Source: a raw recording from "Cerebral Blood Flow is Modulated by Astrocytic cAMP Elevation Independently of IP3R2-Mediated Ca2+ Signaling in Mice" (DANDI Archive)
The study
Astrocytes wrap the brain's blood vessels. The authors ask whether raising astrocyte cAMP changes vessel diameter, and whether calcium release through the IP3 receptor type 2 is needed. In test mice, astrocytes carry bPAC, a bacterial enzyme that makes cAMP under blue light.

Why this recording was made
It is one of many, from the control group compared with the bPAC mice. Female, 12 weeks, ketamine-xylazine anaesthesia; the file metadata lists an Itpr2 mutant strain, but the caption says only control. Somatosensory cortex is seen from above with a one-photon macroscope. Albumin-mScarlet labels plasma, so surface vessels are bright. Left: fluorescence. Right: smoothed change from the first 18 s, from -5% (black) to +5% (white); bright lines on both walls mean widening, dark lines narrowing, one of each movement. Blue light is on from 18.9 to 19.9 s; its leak into the camera can dim all vessels. The clip is an excerpt, 0 to 119.2 s, 150 frames about 0.8 s apart, each averaging four raw frames. Sideways shifts were corrected and broad brightness changes divided out. Even, slow brightening can come from background bleaching. Scale not recorded.

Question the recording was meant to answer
Does the blue-light pulse itself change surface vessel diameter in a control mouse, and if so when and where?

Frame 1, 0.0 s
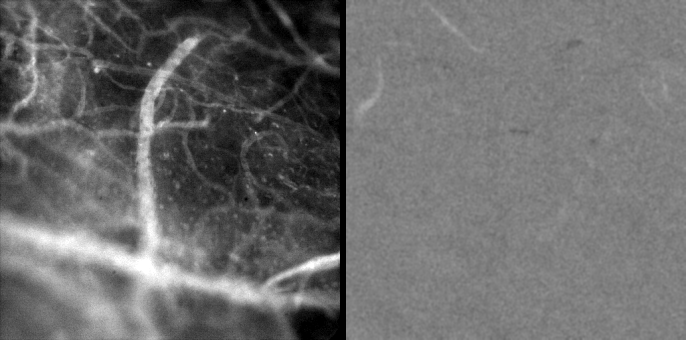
The brain's surface circulation is at rest here, before any light pulse, with nearly all vessels close to their own 18 s average. Albumin-mScarlet fills the plasma, outlining a broad trunk, a thick branch joining it and a mesh of finer vessels. The trunk and thick branch are probably veins, judging by their calibre and confluence, while some slender winding vessels are probably arterioles, though plasma label alone cannot prove it.

Arteriolar smooth muscle sets diameter through its calcium-dependent tone, and neurons, endothelium and astrocyte endfeet can all adjust it; veins are more passive. In bPAC mice, blue light would raise astrocyte cAMP. As a control, this animal should lack that response, so the pulse tests whether light itself, perhaps through heating or direct photorelaxation of muscle, moves the vessels.

The baseline is not perfectly still. A curved slender vessel near the upper left edge and a thin oblique one beside the top are slightly brighter than their average, suggesting they are a little wider or fuller now. Both are probably arterioles in spontaneous vasomotion, common in other cortical recordings. The inner end of a slender transverse vessel, which runs just beside the thick branch's short side branch, is slightly darker along its own course, so its blood content or width differs a little from average. Any light response must exceed such fluctuations.

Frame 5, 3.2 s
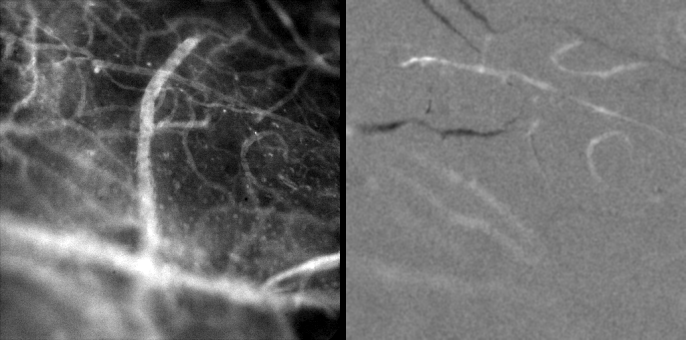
Well before the light pulse, several slender vessels abruptly change together, in opposite directions. They are near average at 1.6 s, begin to diverge faintly at 2.4 s and stand out by 3.2 s. A long thin vessel crossing the thick branch brightens along its length, as do the loop near that branch's tip and the hooked vessel further right. The transverse vessel left of the branch darkens, as does the oblique vessel at the top that was slightly bright at the start, while the trunk and thick branch show no clear change at their walls.

Brighter vessels may be widening and darker ones narrowing, but each mostly changes as one band, so width cannot be separated from plasma content. Flow redistribution could alter the red-cell fraction differently between vessels. Smooth muscle rarely acts this quickly in such a patchwork, so a brief depth shift of the tissue, perhaps a breath, is also plausible. Faint brightening of blurred, probably deeper vessels fits that. Either way, this fluctuation is not light-driven.

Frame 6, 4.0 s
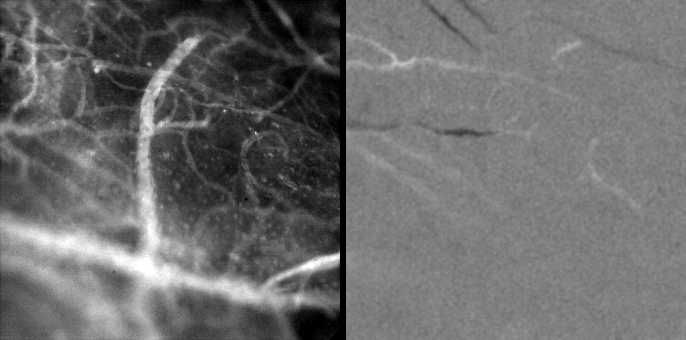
The brightness changes travel along the vessels, which points to moving blood contents more than to vessel walls. In the long thin vessel crossing the thick branch, the brightened stretch ended short of a fork at 3.2 s. By 4.0 s it has reached the fork and entered both daughter vessels, while the signal behind fades. In the hooked vessel, brightness leaves the arch and extends down the lower limb, and in the loop only a short piece stays bright. The darkening of the transverse vessel weakens at its outer end but persists nearer the thick branch.

A plasma-rich, red-cell-poor stretch carried by flow would probably look like this, since red cells exclude labelled albumin; a cell-rich stretch would look dark. Entry into two daughters suggests diverging, arteriole-like flow, though two frames cannot establish direction. My earlier suggestion of a brief depth shift now looks less likely, because that should not advance along vessels. Paired wall lines are absent, so no diameter change is shown, and the light pulse is still to come.

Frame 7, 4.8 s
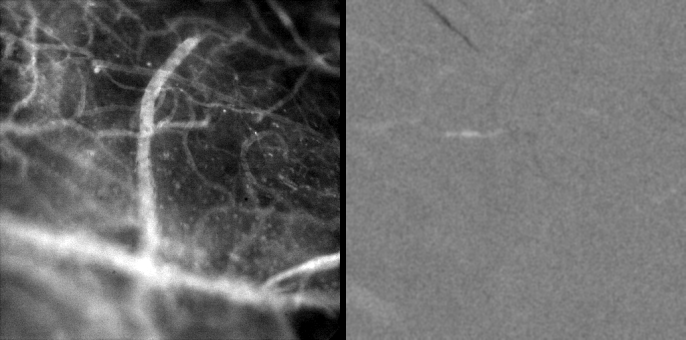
The disturbance ends almost as abruptly as it began, and most vessels are back near their baseline brightness about 2.4 s after it started. The long thin vessel and its daughters, the loop and the hooked vessel have largely faded, as have most blurred deeper vessels, although one beyond the trunk fills only now. The transverse vessel instead flips: the stretch beside the thick branch that was dark at 4.0 s is now bright, probably because a red-cell-rich stretch has passed and plasma-richer blood has replaced it. Muscle reversing its tone within 0.8 s is unlikely, and no paired wall lines appear.

Separate vessels starting and recovering nearly together suggests a shared trigger, perhaps a breath or a skipped heartbeat (xylazine slows the heart) that briefly altered flow. That qualifies my previous note: travelling contents and brief tissue movement could share one cause. The oblique vessel at the top stays dark, though more weakly, so its recovery lags.

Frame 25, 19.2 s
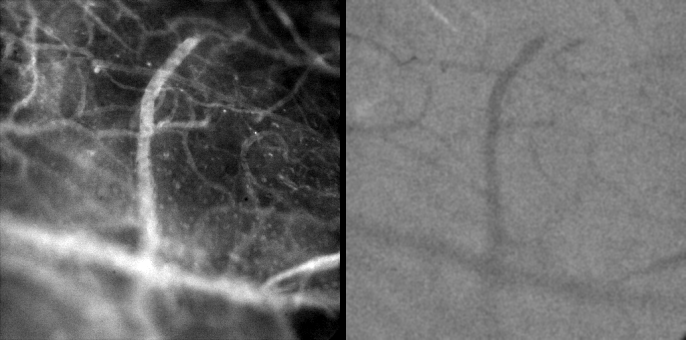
The blue light has just come on, and nearly every vessel dims at once, but the walls give no sign of narrowing. The trunk and thick branch lose about 5 to 7% of their signal across their full width, while that width stays within about 0.4% of baseline. Arteriole muscle driven directly by light can begin to constrict in about 0.3 s (PMC9481242), so speed alone does not exclude muscle. Equal dimming in probable veins at unchanged width makes light leaking into the camera the likely cause.

Before the pulse, blood contents kept fluctuating. The transverse vessel was dark at 7.2 s, while the winding vessel descending from its inner end was bright; by 12.0 s both had reversed. Red cells divide unevenly at diverging branches (PMC7571285), so blood arriving at their meeting point is probably split, plasma-rich into one and cell-rich into the other. From 12.8 to 13.6 s plasma-rich blood moves from the transverse vessel's crossing at the thick branch into its outer stretch, and the loop beyond the branch's tip fills briefly. The oblique top vessel also alternated and remains slightly bright despite the dimming. These smaller, out-of-step events may need only local red-cell traffic.

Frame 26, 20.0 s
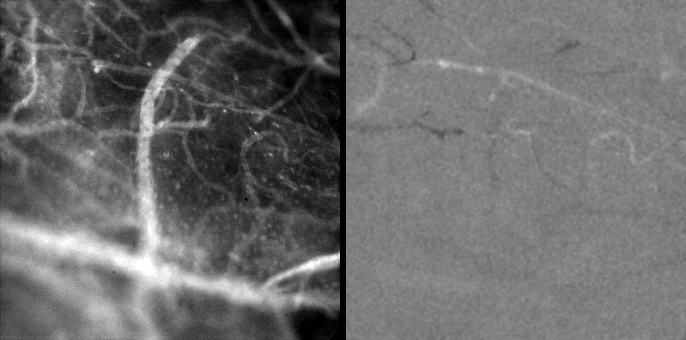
The even dimming lifts as the pulse ends, and the trunk and thick branch return nearly to baseline with no wall lines. Recovery within one frame fits camera leak; muscle would hardly constrict and relax so fast.

What remains is a patchwork much like the one at 3.2 s, before any light. The long thin vessel crossing the thick branch brightens up to just short of its fork, as does the hooked vessel, while the transverse vessel darkens outside the branch and its inner end turns faintly bright. The loop beyond the branch's tip does not join in this time, and its upper end is slightly dark. The oblique top vessel loses its brightness. Each changes mainly as a single band, so plasma-rich and red-cell-rich blood probably still explains this better than diameter, though slight widening of the long vessel cannot be excluded.

The same main vessels repeating with the same signs favours a shared flow trigger. Its timing near the pulse may be coincidence, so it is not evidence of a light response.

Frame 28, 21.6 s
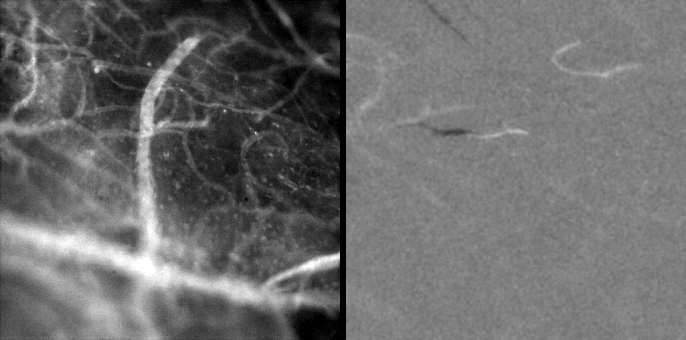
Plasma-rich blood is probably being washed through the fine surface network, giving a sequence of filling and clearing rather than a change in wall tone. At 20.8 s the brightening reaches side branches of the long thin vessel, the fine links below it, the winding descending vessel (faintly dark at 20.0 s) and the hooked vessel's lower limb. By 21.6 s nearly all of these have cleared. The long vessel's rapid return to baseline makes the slight widening I left open at 20.0 s unlikely.

The transverse vessel darkens further at 20.8 s, then keeps only a short dark stretch. Plasma-rich blood advances into it from the inner end at the thick branch, pushing the red-cell-rich stretch outward, while the connecting limb from the long vessel and a fine neighbour deliver plasma-richer blood where they join farther out. The loop beyond the thick branch's tip also brightens late; its upper end was dark at 20.0 s.

The trunk and thick branch stay at baseline without paired wall lines. No light-driven diameter change is visible 1.7 s after the pulse, but a slower one could still follow.

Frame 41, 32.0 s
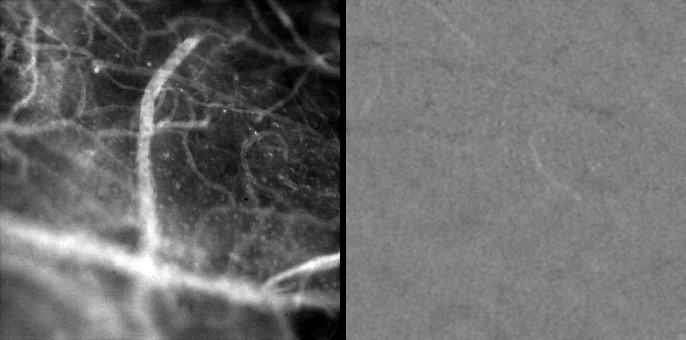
Blood contents keep fluctuating for several seconds after the pulse, then the fine surface network settles, still with no clear change in vessel calibre. By 23.2 s the loop beyond the thick branch's tip has nearly cleared and the oblique top vessel is near baseline, but blurred deeper vessels on the thick branch's outer side are filling. By 24.0 s they are brighter, the loop has refilled, the oblique vessel is dark again and the transverse vessel carries a short dark stretch, a weaker echo of the earlier disturbance.

In the transverse vessel, plasma-rich blood fills the crossing at the thick branch at 24.8 s and the outer stretch at 25.6 s; it fills the crossing again at 26.4 s and the outer stretch at 27.2 s. Two repeats in the same order suggest plasma-rich stretches travelling outward along one vessel, rather than alternate filling from opposite ends.

At 28.8 s most vessels are quiet. The oblique vessel is bright at 30.4 s and fading by 32.0 s, when the winding vessel brightens faintly. The long thin vessel is faintly dark in places; slight narrowing is possible, but the change is weak and lacks paired wall lines. About 12 s after the pulse, the trunk and thick branch walls show no light-driven response.

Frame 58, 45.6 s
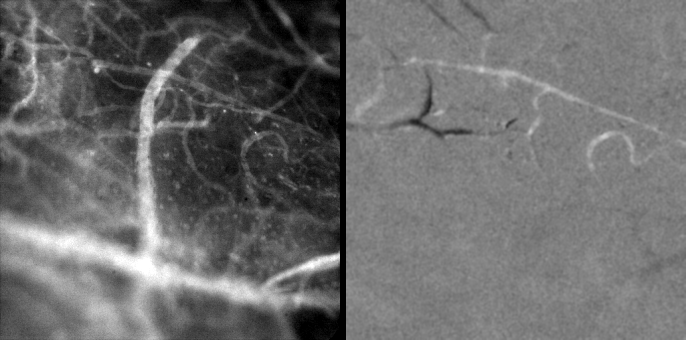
Red-cell traffic drifts slowly for about 10 s, then the network abruptly switches, with no new light pulse. From 34.4 s the transverse vessel darkens mildly where it crosses the thick branch. By 43.2 s the winding vessel is distinctly bright from their meeting point downward, probably because red cells are split unevenly there. From 36.8 to 44.0 s a blurred arc beyond the trunk is dark, probably red-cell-rich blood in a deeper curved vessel, and it clears as the network switches.

By 45.6 s most of the pattern of 3.2 s has returned. Plasma-rich blood probably fills the long thin vessel and hooked vessel, though not the loop, while red-cell-rich blood fills all three limbs of a junction on the transverse vessel, making them strongly dark. The winding vessel has largely cleared, and the oblique top vessel has flipped from bright to dark, as it did at 20.8 s.

This recurrence 26 s after the pulse supports a spontaneous, irregular shift in shared flow, and makes the 20.0 s episode more likely coincidence. Some tone change could be its hidden cause, but single bands cannot show it. The trunk and thick branch walls remain unchanged.

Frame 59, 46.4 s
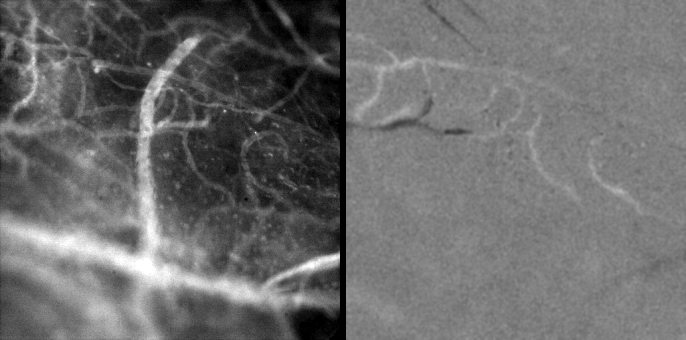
Plasma-rich blood is probably flowing on along the long thin vessel and clearing behind, repeating the sequence seen at 4.0 s. The bright stretch ended just short of the fork at 45.6 s. It now fills the daughters, while the far end beyond the thick branch has faded, which strengthens the diverging, arteriole-like reading. A connecting limb brightens from its end near the long vessel while its lower part stays dark, as if plasma-rich blood is replacing the cell-rich blood within it. Brightness also moves down the winding vessel and the hooked vessel's lower limb.

In the transverse vessel, the strong dark stretch shrinks to a piece at the thick branch, with a second dark stretch in the outer limb. The bright line beside that outer limb lies mainly on a finer neighbour that runs alongside and joins it, so plasma-rich blood is probably arriving there while the transverse vessel still carries cell-rich blood. Such joining fits a converging venule. The trunk and thick branch walls remain unchanged, so no light-driven diameter change is evident.

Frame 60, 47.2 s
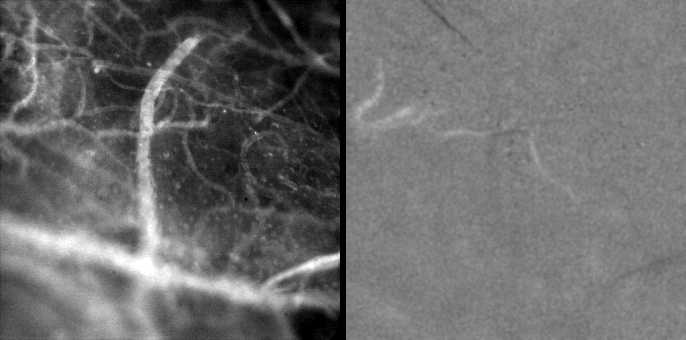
Plasma-rich blood is probably washing out of the fine network, ending the disturbance within about 1.6 s of its peak, much as at 4.8 s. The long thin vessel and hooked vessel are back near baseline. The curved daughter reaching down toward the transverse vessel stays bright, mostly in its lower part, as does the fine neighbour that joins the outer limb.

In the transverse vessel, the strongly dark piece beside the thick branch has turned bright, while a fainter dark stretch now lies farther in, leading toward the still-bright winding vessel. The cell-rich blood has probably moved outward, as the plasma-rich stretches did at 25.6 and 27.2 s, with plasma-rich blood behind it; the faint inner dark stretch would then be the next blood to enter, split cell-rich from the plasma-rich winding vessel. The connecting limb's dark lower part has turned bright, which supports plasma replacing cells there. The outer limb itself is now bright too.

The oblique top vessel again recovers late. The trunk and thick branch still lack paired wall lines, so no change in calibre is evident.

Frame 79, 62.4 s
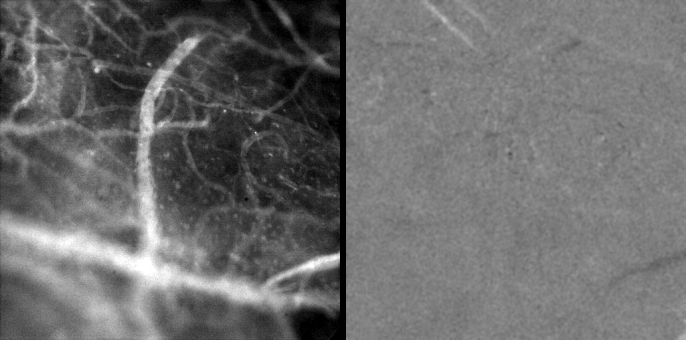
The fine network has returned to slow, local red-cell traffic, with no repeat of the 45.6 s pattern evident by 62.4 s. The curved daughter stays bright until about 53 s and then fades gradually. Plasma-rich blood probably crosses the transverse vessel twice, each time within about 1.6 s: it brightens the part at the thick branch at 53.6 s and the outer stretch at 54.4 s, then again at 56.8 and 57.6 s. Between and after these passages the outer stretch is back near baseline, and the winding vessel does not share the filling. The repeated order supports outward flow.

The oblique top vessel has moved from dark to bright. At 62.4 s a parallel line brightens beside it, but this probably lies on a neighbouring slender vessel rather than an opposite wall, so it is not evidence of widening.

The bright tributary joining the trunk's far end carries a single dark band, more distinct than at 47.2 s. Its signal has been fading gradually since before the pulse, now by about 3%, while its width has changed by less than about 0.5%, so slow loss of label signal is likelier than narrowing. The trunk and thick branch remain unchanged over 40 s after the pulse.

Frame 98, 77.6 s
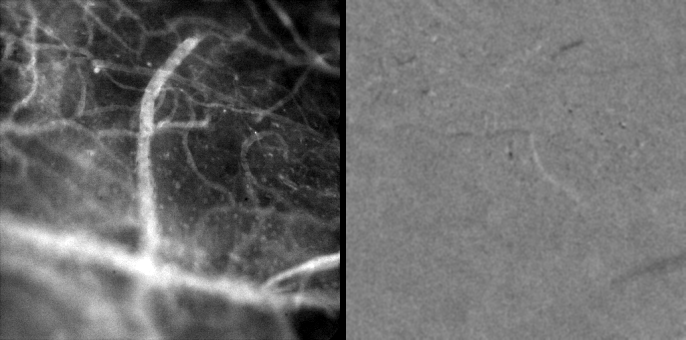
The shared disturbance returns in a weak form, and then red-cell traffic continues as local, brief events in separate paths. At 64.0 s the long thin vessel, its curved daughter and the hooked vessel brighten faintly. By 64.8 s the long vessel has cleared, brightness has moved to the upper daughter and the hooked vessel's lower limb, and the oblique top vessel has flipped to dark; the loop beyond the thick branch's tip fills by 65.6 s. The strongest local event is in that loop: nearly quiet at 70.4 s, it is brightly filled along its bend by 72.8 s and cleared by 75.2 s, leaving its upper end dark. Plasma-rich blood followed by cell-rich blood probably explains this, because muscle would rarely relax and reconstrict so fast. The long thin vessel then stays near baseline, so a local trigger fits.

In the transverse vessel, brightness moves from the crossing at 71.2 s to the outer stretch at 72.8 s. By 77.6 s the crossing stretch is dark and the winding vessel bright, repeating the uneven split of 43.2 s.

The tributary keeps its dark band, with its signal down about 4% at nearly unchanged width, so slow narrowing is unlikely. The trunk and thick branch remain unchanged.

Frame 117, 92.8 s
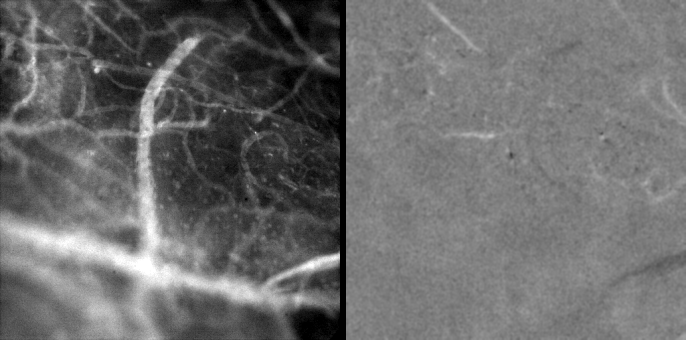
Red-cell traffic keeps varying within individual paths, while the trunk and thick branch show no change in calibre 73 s after the pulse. In the transverse vessel, plasma-rich blood probably fills the inner crossing at 79.2 s and the outer stretch at 80.0 s, is gone by 82.4 s and returns to the outer stretch at 84.8 s, again in outward order. The vessel carries short dark pieces at 88.0 and 90.4 s, then the stretch beside the thick branch brightens strongly by 92.8 s. Muscle would hardly cycle tone this quickly.

The curved vessel at the upper left reverses more slowly, from dark at 80.0–82.4 s to bright at 88.0 s, and the oblique top vessel stays bright from 88.0 to 92.8 s. Slow vasomotion could contribute, but single bands cannot separate it from changing contents.

By 92.8 s, fine vessels beyond the hooked vessel brighten while the long thin vessel stays near baseline, so this is not the shared 45.6 s pattern. The tributary's band persists as slow fading across its width, without measurable narrowing.

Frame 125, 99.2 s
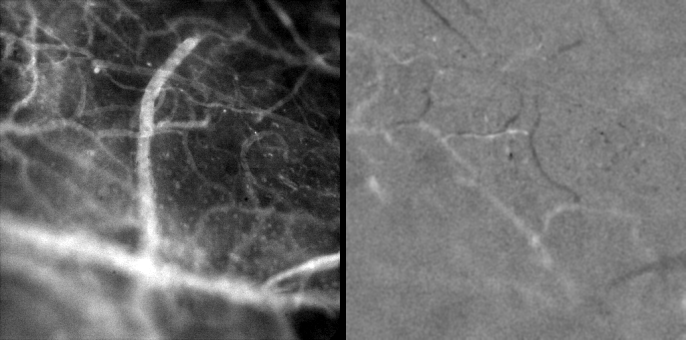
Red-cell traffic settles, then the network switches again, nearly 80 s after the light pulse. Plasma-rich blood moves from the inner to the outer transverse vessel by 93.6 s, leaving a weak dark stretch until 96.8 s.

By 98.4 s plasma-rich blood probably fills the transverse vessel where it crosses the thick branch, while red-cell-rich blood fills the winding vessel, reversing the split seen at 77.6 s. A blurred, probably deeper vessel running obliquely from the transverse vessel toward the trunk also brightens. By 99.2 s brightness spans most of its length and an arched vessel joining it, more consistent with moving contents than widening, though a depth shift could contribute.

The oblique top vessel again flips from bright to dark, but the long thin vessel does not brighten. A shared flow disturbance therefore need not reproduce the 45.6 s pattern. The thick branch and trunk still lack paired wall lines, and the tributary's dark band persists.

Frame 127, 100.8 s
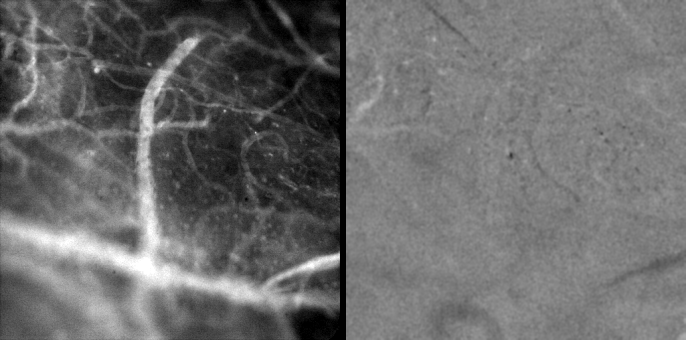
Plasma-rich blood probably drains through the blurred, deeper oblique vessel and out along the transverse vessel, and the disturbance is over within about 1.6 s. By 100.0 s the arched vessel and the end near the trunk have cleared first, while brightness concentrates at the oblique vessel's upper end and in the adjoining outer stretch of the transverse vessel. By 100.8 s only a faint bright stretch remains, farther outward. Clearing from one end favours moving contents over widening or a depth shift.

The order suggests flow away from the trunk. The oblique vessel and the fading crossing stretch would then converge into the outer transverse vessel, as venules do.

The blurred arc beyond the trunk, last dark at 44.0 s, turns dark again by 100.0 s, probably as red-cell-rich blood refills that deeper curved vessel. The winding vessel's red-cell-rich blood clears more slowly, and the oblique top vessel again lags. The trunk and thick branch show no paired wall lines, and the tributary's dark band persists, so there is still no evident light-driven change in calibre.

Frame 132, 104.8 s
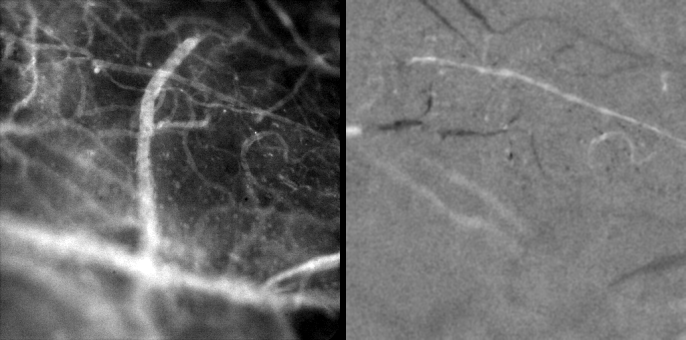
The shared flow disturbance returns about 85 s after the light pulse, after roughly 2 s of near quiet. It appears faintly at 104.0 s and is strong by 104.8 s. Plasma-rich blood probably fills the long thin vessel and hooked vessel, while red-cell-rich blood darkens the transverse vessel and its connecting limb, largely repeating the patterns of 3.2 and 45.6 s. The oblique top vessel was already dark, and its neighbour now darkens too. Recurrence at irregular intervals further supports a spontaneous shift in flow, though a brief tone change upstream could drive it.

Two blurred, probably deeper vessels brighten first toward the trunk, then up to the transverse vessel. That order supports flow away from the trunk, as inferred at 100.8 s. They are probably neighbouring vessels rather than two walls of one, though blur leaves some doubt.

The trunk and thick branch still lack paired wall lines, and the tributary's dark band is unchanged, so no light-driven diameter change is evident.

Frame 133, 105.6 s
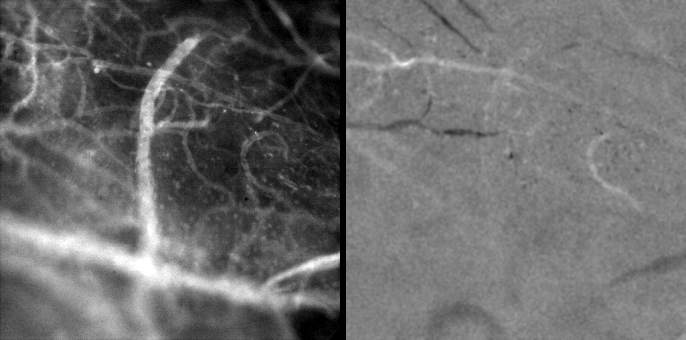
Plasma-rich blood is probably flowing through the fork of the long thin vessel again, in the sequence seen at 4.0 and 46.4 s. The front stood just short of the fork at 104.8 s; now both daughters are bright and the stretch beyond the thick branch has nearly cleared. In the hooked vessel, brightness leaves the arch for the lower limb, and the connecting limb again brightens from its upper end.

In the transverse vessel, red-cell-rich blood now reaches the outer end, where plasma-rich blood was bright at 104.8 s, and the dark stretch shortens at its inner end. The deeper oblique vessels clear near the trunk, leaving only a faint outer remnant. Both support outward, converging flow.

The blurred dark arc beyond the trunk, present since 100.0 s, stays dark, so cell-rich blood in a deeper curved vessel remains the likely reading; its persistence makes brief tissue movement unlikely. The trunk and thick branch still show no paired wall lines.

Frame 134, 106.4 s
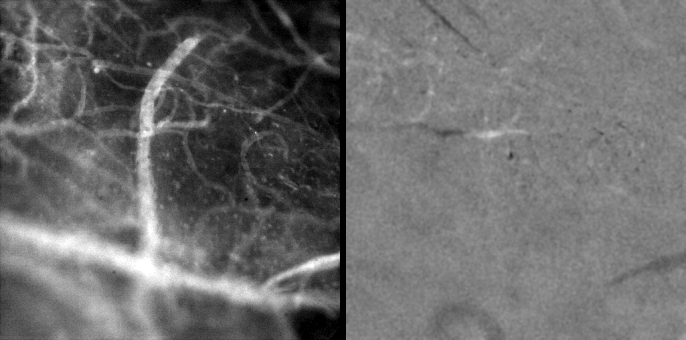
Plasma-rich blood is probably replacing the red-cell-rich blood from the inner end of the transverse vessel, as the disturbance ends about 1.6 s after its peak. The long thin vessel, its daughters and the hooked vessel have returned close to baseline. In the transverse vessel, the crossing at the thick branch and the stretch just inward of it are now bright, while the dark stretch survives only farther out and fades in the outer limb. That bright-behind-dark order again supports outward flow. The connecting limb's dark lower part has turned faintly bright as it nears the transverse vessel, so it too is probably delivering plasma-richer blood, as at 47.2 s.

The oblique top vessel stays dark, lagging once more. The arc beyond the trunk remains dark and unchanged in place, as expected for a fixed, out-of-focus vessel below the fine network; its slower contents do not follow this brief disturbance. The trunk and thick branch show no paired wall lines, and the tributary's dark band persists, so there is still no evident light-driven diameter change.

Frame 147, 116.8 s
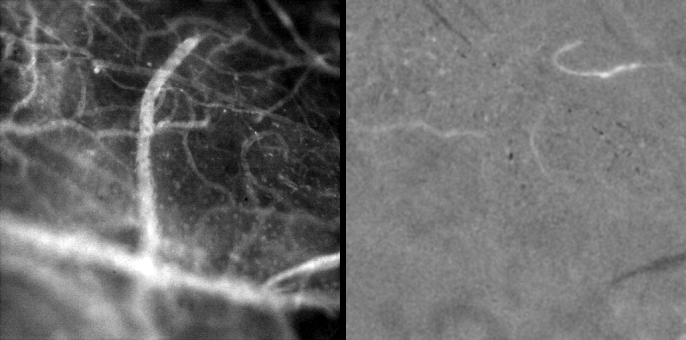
The strong disturbance subsides, but a weaker shared shift follows at 112.0–112.8 s. Most vessels are near baseline by 108.0 s. At 112.8 s plasma-rich blood probably fills the long thin vessel and both daughters, the connecting limb, the hooked vessel, the winding vessel and the transverse vessel's crossing at the thick branch, while the outer transverse vessel is at most faintly dark. By 113.6 s brightness has moved to that outer stretch and the rest has largely cleared, an order that again fits outward flow. Unlike at 104.8 s, the connecting limb carries plasma-rich blood from the start, so the shared shift varies in how it divides red cells.

The loop beyond the thick branch's tip brightens weakly at 109.6 s, clears, then fills strongly along its bend between 115.2 and 116.8 s. This resembles its 72.8 s event, with the long thin vessel near baseline at 116.8 s. Local plasma-rich filling remains likelier than widening, since the change is a single band that rises within 1.6 s. The winding vessel brightens again.

The oblique top vessel stays dark with small fluctuations, and the tributary keeps fading at unchanged width. About 97 s after the pulse, the trunk and thick branch show no paired wall lines.

